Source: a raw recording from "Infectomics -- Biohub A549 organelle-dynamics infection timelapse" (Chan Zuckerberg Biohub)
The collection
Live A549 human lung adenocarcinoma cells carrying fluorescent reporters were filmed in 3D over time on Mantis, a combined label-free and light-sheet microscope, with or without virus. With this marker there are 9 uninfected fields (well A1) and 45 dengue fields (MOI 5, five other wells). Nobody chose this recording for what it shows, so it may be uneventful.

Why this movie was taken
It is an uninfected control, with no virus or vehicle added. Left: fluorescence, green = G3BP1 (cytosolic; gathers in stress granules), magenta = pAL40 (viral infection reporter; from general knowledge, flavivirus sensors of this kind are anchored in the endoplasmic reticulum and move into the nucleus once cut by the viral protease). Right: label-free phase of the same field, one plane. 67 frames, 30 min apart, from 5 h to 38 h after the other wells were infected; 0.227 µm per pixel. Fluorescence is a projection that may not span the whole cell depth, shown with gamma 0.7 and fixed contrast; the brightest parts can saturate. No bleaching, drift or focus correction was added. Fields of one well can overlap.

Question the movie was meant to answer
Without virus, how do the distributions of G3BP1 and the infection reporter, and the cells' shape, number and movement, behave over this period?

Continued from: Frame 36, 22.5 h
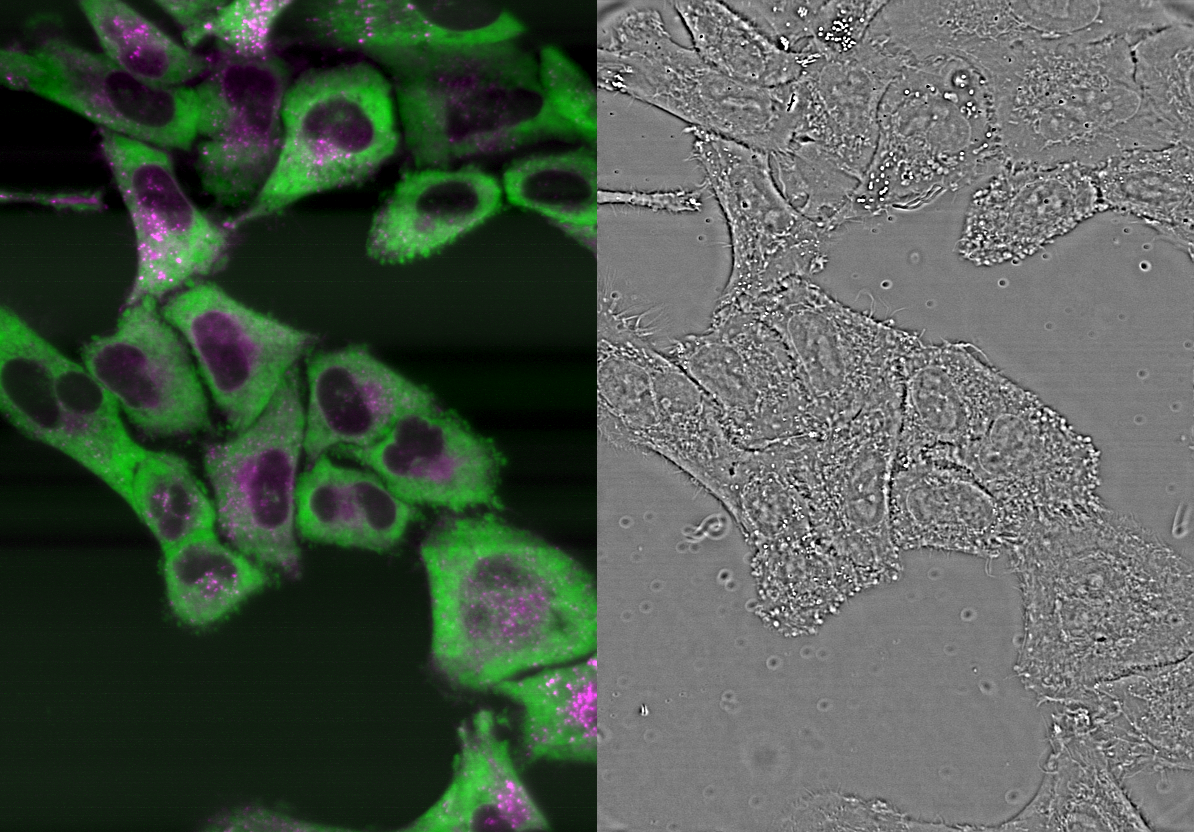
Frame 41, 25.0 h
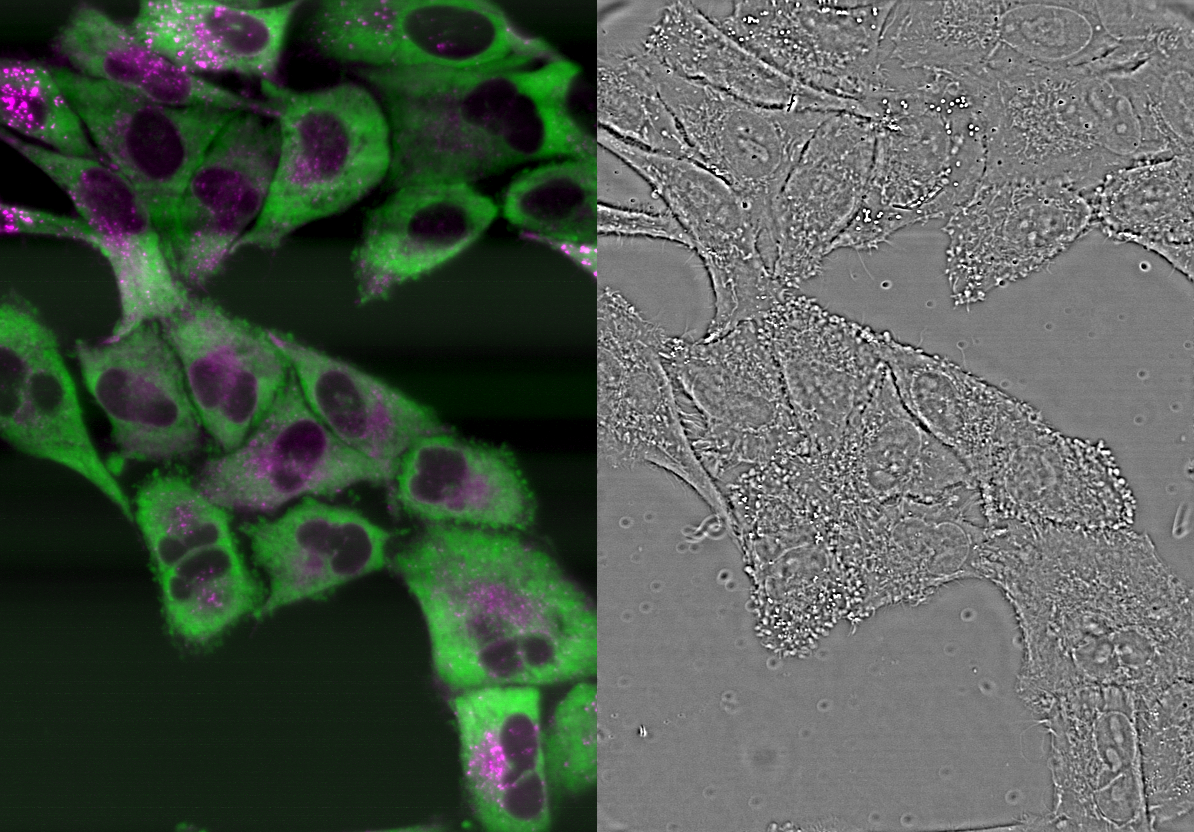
The two daughters of the lower-edge mitosis press closely together after dividing. A G3BP1-poor cleft separates them at 22.0 h; it closes from 22.5 h, and by 24.0 h they share one rounded outline with their lobed nuclei nearly abutting. A thin, curved border still runs between the nuclei in phase at 24.5 h, and each nucleus keeps its own pAL40 cluster on its far side. Tight adhesion of two polarised sisters fits this best; furrow regression into one binucleate cell would look similar and is not excluded. The flat right-hand cell again shows separate nuclei by 24.0 h. It had shown several nuclear compartments before 18 h, so it was already multinucleate, with perinuclear membranes and cytoplasm masking them in between.

The binucleate far-side cell pulls away, narrowing to a tail near the daughters. The upper cells close ranks around the bridging daughter, whose arm thins to a tail at 24.0 h, then broadens against the island by 25.0 h. Some of its pAL40 puncta lie over the nucleus at 24.0–24.5 h, yet a thin nuclear outline persists around a dim interior, and finer puncta fill the arm at 25.0 h; they move within the cytoplasm without any sign of nuclear entry. G3BP1 stays diffuse, without clear stress granules.

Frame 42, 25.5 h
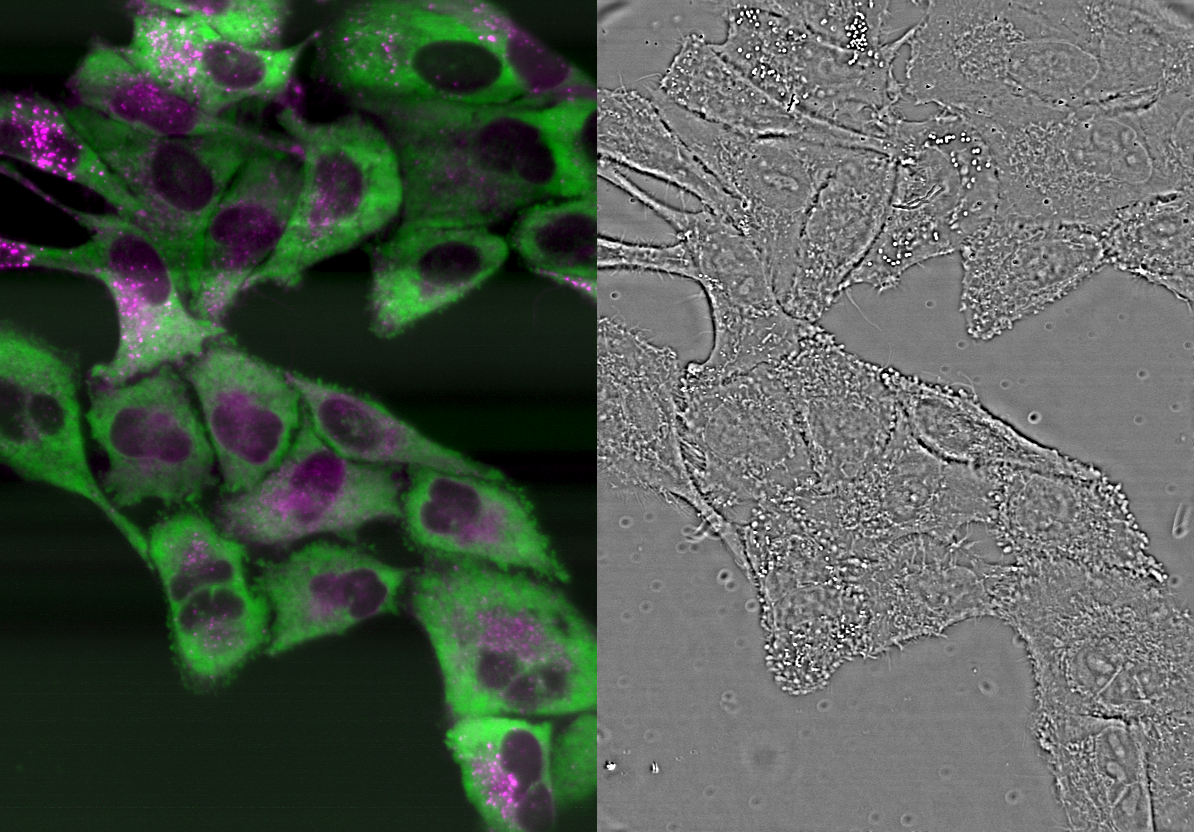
The bridging spindle-cell daughter is strengthening its hold on the island. Its foot broadens and sends a short, pointed edge along the island's upper border, probably as new adhesions form there. Its pAL40 puncta look larger and brighter in the arm than at 25.0 h, but the whole field shifts by about 9 µm in this half hour, so new lighting or imaged depth could explain the change as well as transport. The nuclear outline stays intact around a dimmer interior, so the reporter has not entered the nucleus.

Other contacts give way. A slit opens above this daughter, leaving a thin pAL40-marked strand to its neighbour, and a gap appears beside the curved upper cell. On the island's right, the outer cell draws a pointed end along the large binucleate cell, while fibres span the widening gap behind it.

The lower-edge pair keeps a thin G3BP1-containing strip and a faint border between its nuclei, and pAL40 still clusters on the far side of each, so two closely apposed daughters remain likelier than one binucleate cell. G3BP1 stays diffuse throughout this remodelling, without clear stress granules.

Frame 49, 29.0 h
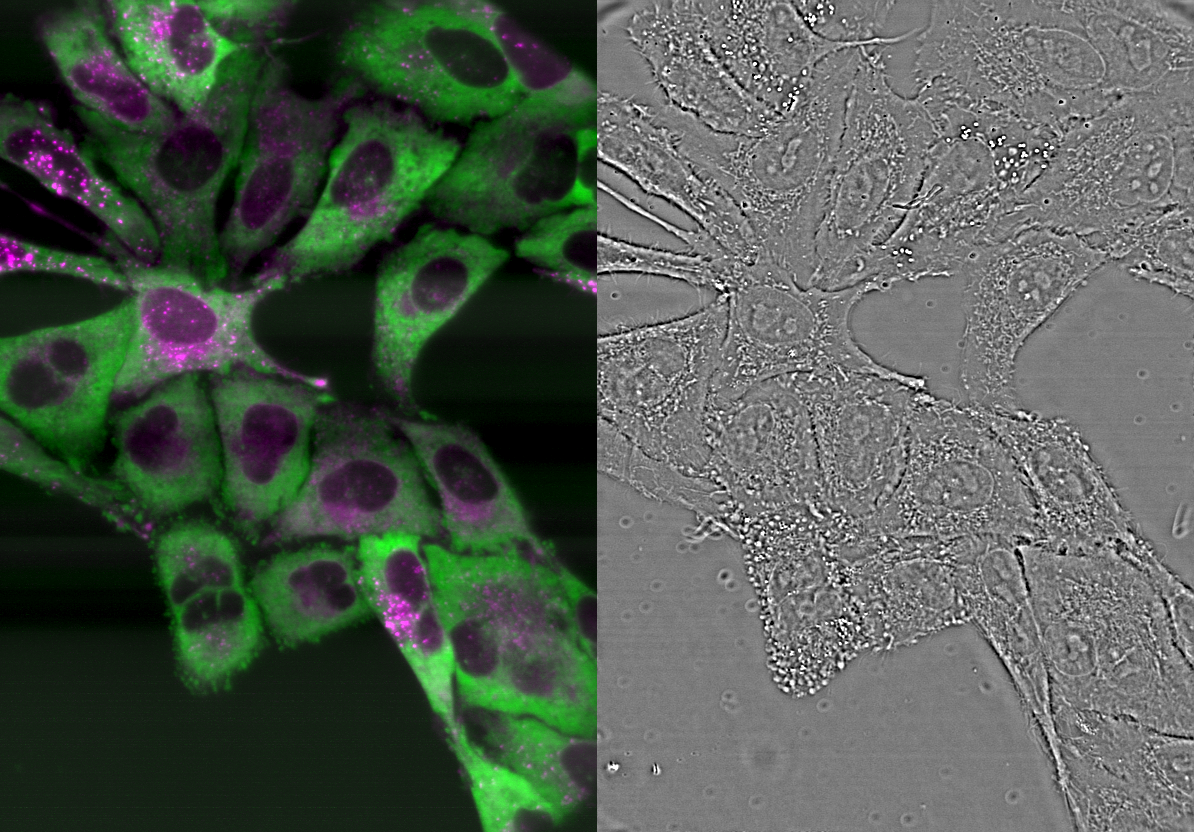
The island is exchanging neighbours, and a migrating cell plugs one of its gaps. From below, a G3BP1-bright, apparently binucleate cell loaded with pAL40 puncta sends a thin process along the large binucleate cell's free edge by 27.0 h, then follows it, wedging between that cell and the island's lower cell by 29.0 h. Its long tail still lags, so rear adhesions are probably releasing slowly. The island's upper-edge cell drops its long extension by 26.5 h and spreads into the place left by the outer cell, which slides away.

The bridging daughter spreads and grows a curved arm with a pAL40-rich tip. The far-side binucleate cell loses its tail by 26.5 h, then advances to meet this daughter. Haze over the daughter's nucleus seems stronger, but pAL40 still outlines the nucleus and is brightest in the cytoplasm beside it, so this is probably ER-held reporter above or below rather than cleavage.

The lower-edge pair remains in one outline, with a thin G3BP1-containing strip between its nuclei and a separate pAL40 cluster beyond each, still consistent with two tightly apposed daughters. No new division is evident, nor are clear stress granules.

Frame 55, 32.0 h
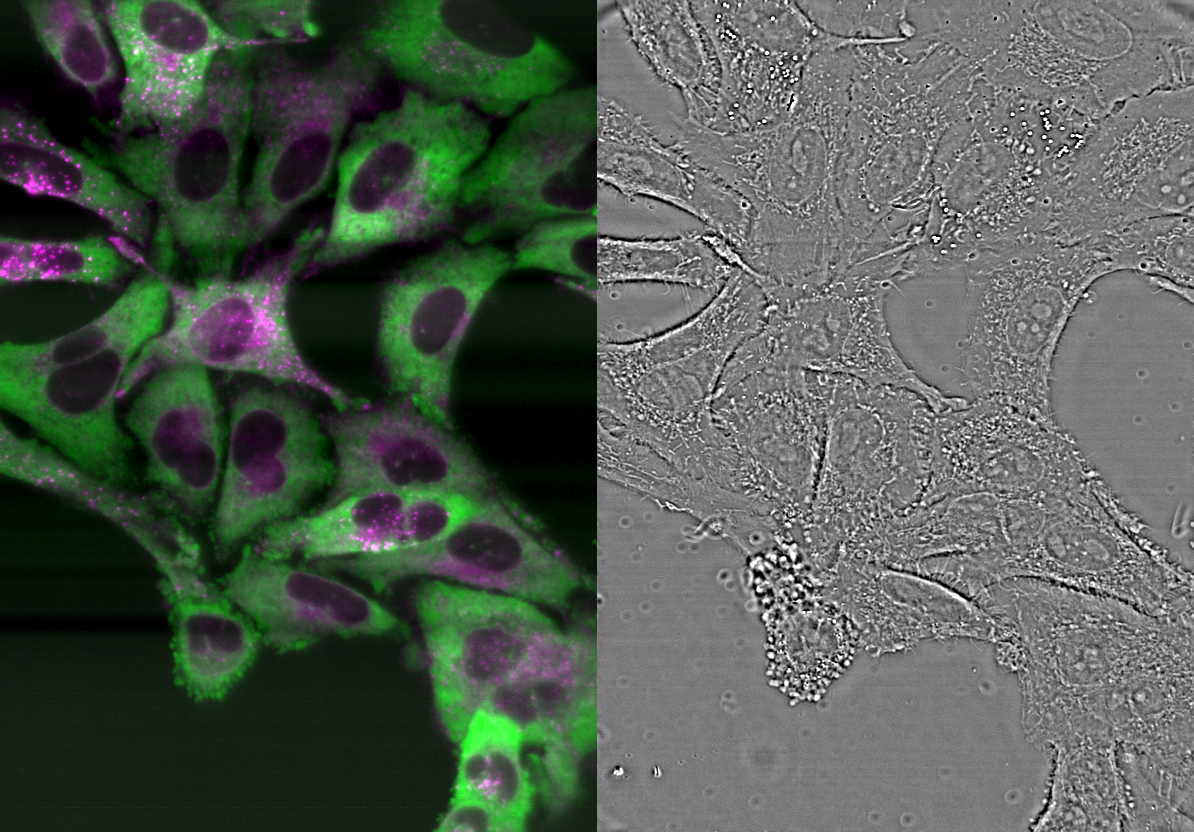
The island absorbs the migrating binucleate cell while its lower-edge pair loses its hold. The migrant's rear adhesions release by 29.5 h; its tail snaps in, and it rounds, turns and stretches crosswise beneath the upper island cells by 31.0 h. Its pAL40 puncta gather on one side of its nuclei and then lie partly over them, as if the endomembranes reorient with the cell.

The lower-edge pair stays quiet until 31.0 h, then contracts within half an hour, opening a gap to the island. Its halves part along the line between their nuclei, as two separate daughters would. By 32.0 h one half is a mass of blebs with little fluorescence, while the other keeps the only visible nucleus. The blebbing half may have lifted above the imaged depth or be dying.

Below the large binucleate cell, a G3BP1-bright cell enters mitosis with apparently two unequal nuclei, visible at 30.5 h. It contracts at 31.0 h as G3BP1 mixes through the nuclear space, is a sphere with internal bands at 31.5 h, and is probably two daughters with re-formed nuclei by 32.0 h. Division of a binucleate cell risks a multipolar spindle. G3BP1 elsewhere remains diffuse.

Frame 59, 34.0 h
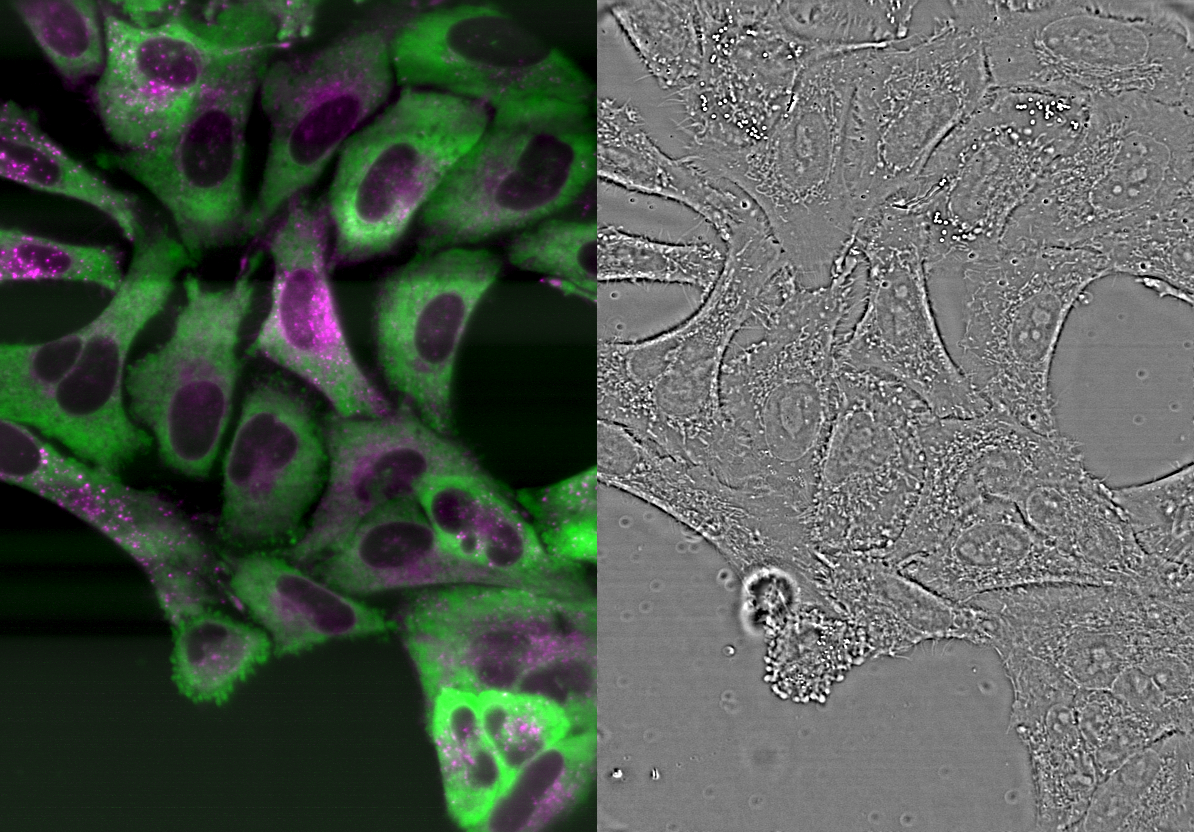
The lower island is being rearranged by crawling cells while one cell at its edge apparently dies. The blebbing half of the lower-edge pair condenses into a compact, refractile sphere with almost no G3BP1 or pAL40 signal by 33.5–34.0 h; death with loss of cytosol is now likelier than recovery. Its partner stays attached, still blebbing, with a G3BP1-excluding nucleus, so the fates of the two sisters diverge.

The migrant binucleate cell retracts its rear after 32.0 h and squeezes toward the island's right side, its pAL40 puncta staying between its nuclei. The neighbour's nucleus bends as it passes, probably from compression, though overlap could contribute. A lower-island cell pushes a ragged lamella upward from 33.0 h and takes the space left when the bridging daughter drops its left arm.

The G3BP1-bright pair respreads, and by 33.5–34.0 h both daughters hold two or more nuclear compartments around a pAL40 cluster. Faulty chromosome segregation is likely, as expected when a binucleate mother divides. G3BP1 still forms no clear stress granules.

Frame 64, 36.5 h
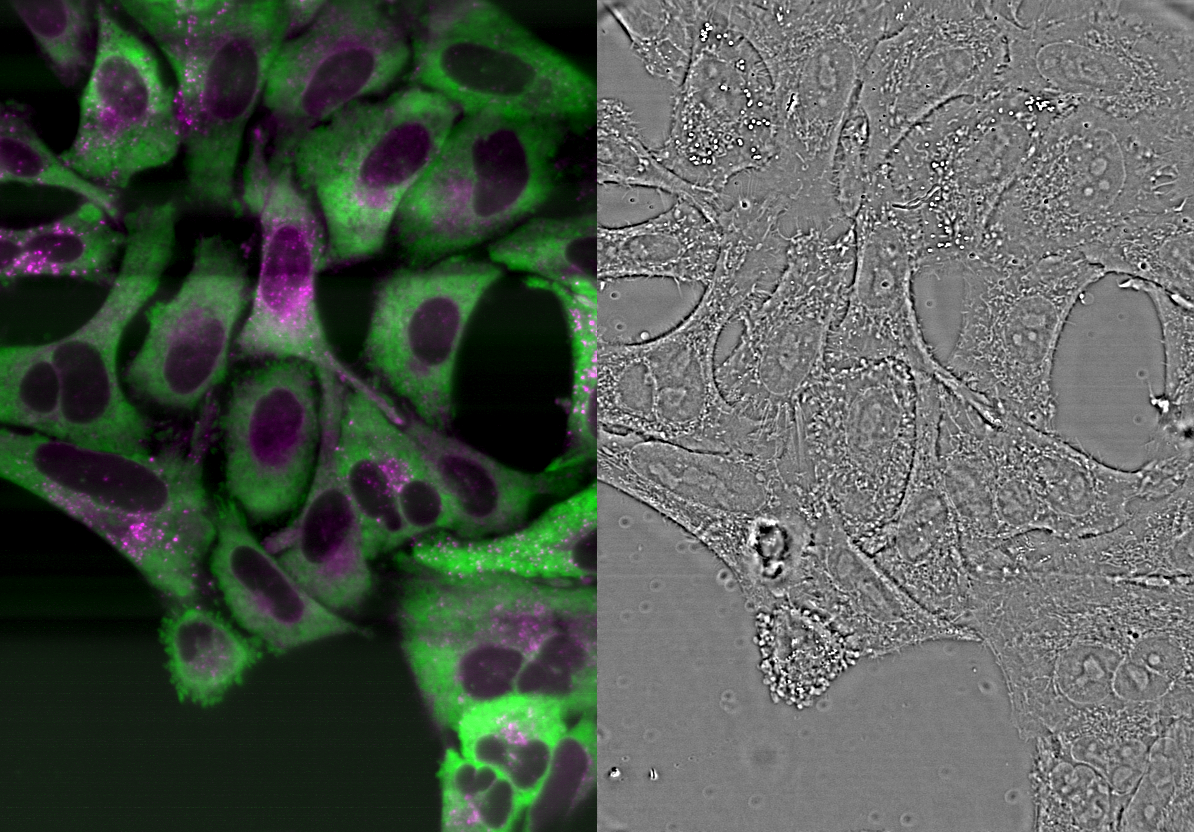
The lower island is being pushed apart from within as the migrant binucleate cell turns back and spreads between two residents. By 36.5 h one resident is displaced to each side, and the bent nucleus is a smooth oval again, as expected if neighbours had squeezed it reversibly. A G3BP1-bright cell then extends a tapered process beneath the island.

The bridging daughter's lower foot narrows to a tail from 35.5 h as its body shifts upward; puncta gather behind its nucleus. In the lower-left spread cell, the nucleus instead advances into the arm, with puncta clustering ahead of it, so pAL40 position does not simply mark the rear.

The dead sphere shrinks to irregular debris, while its partner survives, attached and still blebbing. Nuclear compartments persist in both daughters of the G3BP1-bright pair, so they have not merged into single nuclei in the hours since division.

Stronger haze over one island nucleus probably reflects overlying reporter. G3BP1 forms no clear stress granules.

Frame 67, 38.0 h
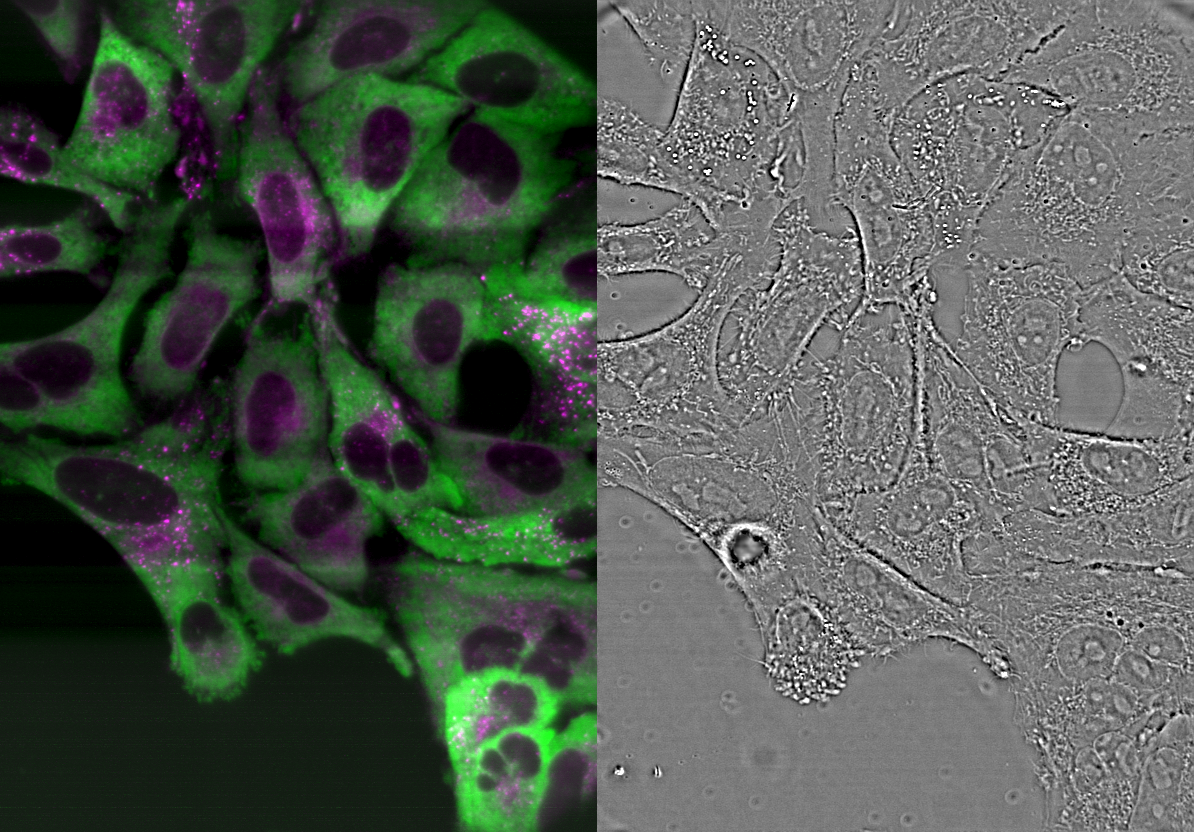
Tail retraction and crowding from the side are again remodelling the island. The bridging daughter's long tail thins, then withdraws to a short foot by 38.0 h, leaving pAL40-marked strands and opening a gap above the oval island cell. Alongside, the migrant binucleate cell narrows into an upward taper. The paler cell beside it drops its upward arm and its upright nucleus turns oblique, probably as pulling on the cell relaxes.

A pAL40-loaded cell spreads into the large gap on the island's right, closing much of it; its puncta disperse through the new lamella, as expected of carried vesicles. The G3BP1-bright cell's process beneath the island breaks back to a blunt end by 37.5 h, then re-advances.

The blebbing survivor joins the lower-left cell's lengthening arm and now blebs mainly along its free edge, suggesting recovering adhesion. The refractile remains persist.

No new mitosis appears. After 33 h, G3BP1 still shows no clear stress granules. pAL40 keeps uneven puncta plus a faint cytoplasmic pool that outlines the nuclei and stays dimmer inside them, the virus-free baseline.

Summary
Uninfected A549 cells grow as a loose, motile epithelium. They crawl with lamellae and contractile tails, make and break contacts, and fill open substrate. About 13 cells in view at 5 h become about 27 at 38 h, and the occupied area rises from roughly two-fifths to at least two-thirds of the field, through division and also immigration. A field shift of about 14 µm between 24.5 and 25.5 h adds to this by trading empty substrate for the denser upper group. Mitotic cells round up on retraction fibres, G3BP1 mixes through the former nuclear space, and daughters respread with G3BP1-excluding nuclei within about an hour or two. I followed divisions finishing near 8.0, 8.5, 14.0 (two cells), 15.5, 17.0, 22.0 and 32.0 h. The lower-edge sisters from 22 h stayed tightly apposed, then parted at 31–32 h; one apparently died by 34 h, and the other stayed attached while blebbing. A migrant binucleate cell wedged into the island from 27 h and displaced its residents by 36.5 h. Throughout, G3BP1 stayed cytosolic, as expected while translation continues, and pAL40 puncta moved within cells and passed to daughters.

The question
The movie answers it partly. G3BP1 remains diffuse, nucleus-excluded and without clear stress granules, most directly in the 5, 14, 22.5, 32 and 38 h frames, although small granules could escape a projection sampled every 30 min. pAL40 occupies uneven, mobile puncta and a faint cytoplasmic pool that outlines the nuclei, as ER and nuclear envelope would; typical nuclei stay at about 0.6–0.7 of the surrounding cytoplasm, so weak haze alone cannot signal infection. Responsiveness can only be judged elsewhere: in one dengue field of the same plate, nuclei are typically more than seven times brighter in pAL40 than their surroundings from 16 h, and bright G3BP1 granules appear. Cells here become more numerous and crowded, and switch between spread, elongated and rounded shapes (7.5–8.5, 13.5–14, 29–32 h). The edges let cells in and out, so this field gives no true growth or death rate. One field cannot set the control range.

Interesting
1. Nuclear abnormality persists through crowding and can be passed on. Several cells are bi- or multinucleate. The G3BP1-bright cell that divided near 32 h apparently had two nuclei at 30.5 h, and both daughters hold several nuclear compartments from about 33.5 h to 38 h. Missegregation in a binucleate mother is likely, though lobulation or overlap could mimic it. Chromatin and lamin markers with faster 3D imaging would separate these.

2. Bright pAL40 puncta thin out by about two-fifths per cell area between 5 and 25 h, then level off; another uninfected field of this well falls by about half. Mean pAL40 and G3BP1 signal fall too, so bleaching, dilution by division, cell thinning, turnover or cell replacement could each contribute; the decline is clear, its cause is not. Lysosome and ER markers, a lysosomal inhibitor, nocodazole and unexposed fields would test the puncta's identity, transport and loss.

3. The spindly cell's daughters appeared along its main retraction-fibre axis at 14 h, which was also its long axis before rounding. Other cells use both cues [PMC7521479], and one case cannot separate them. Micropatterned or laser-cut fibres with a spindle marker would test it.

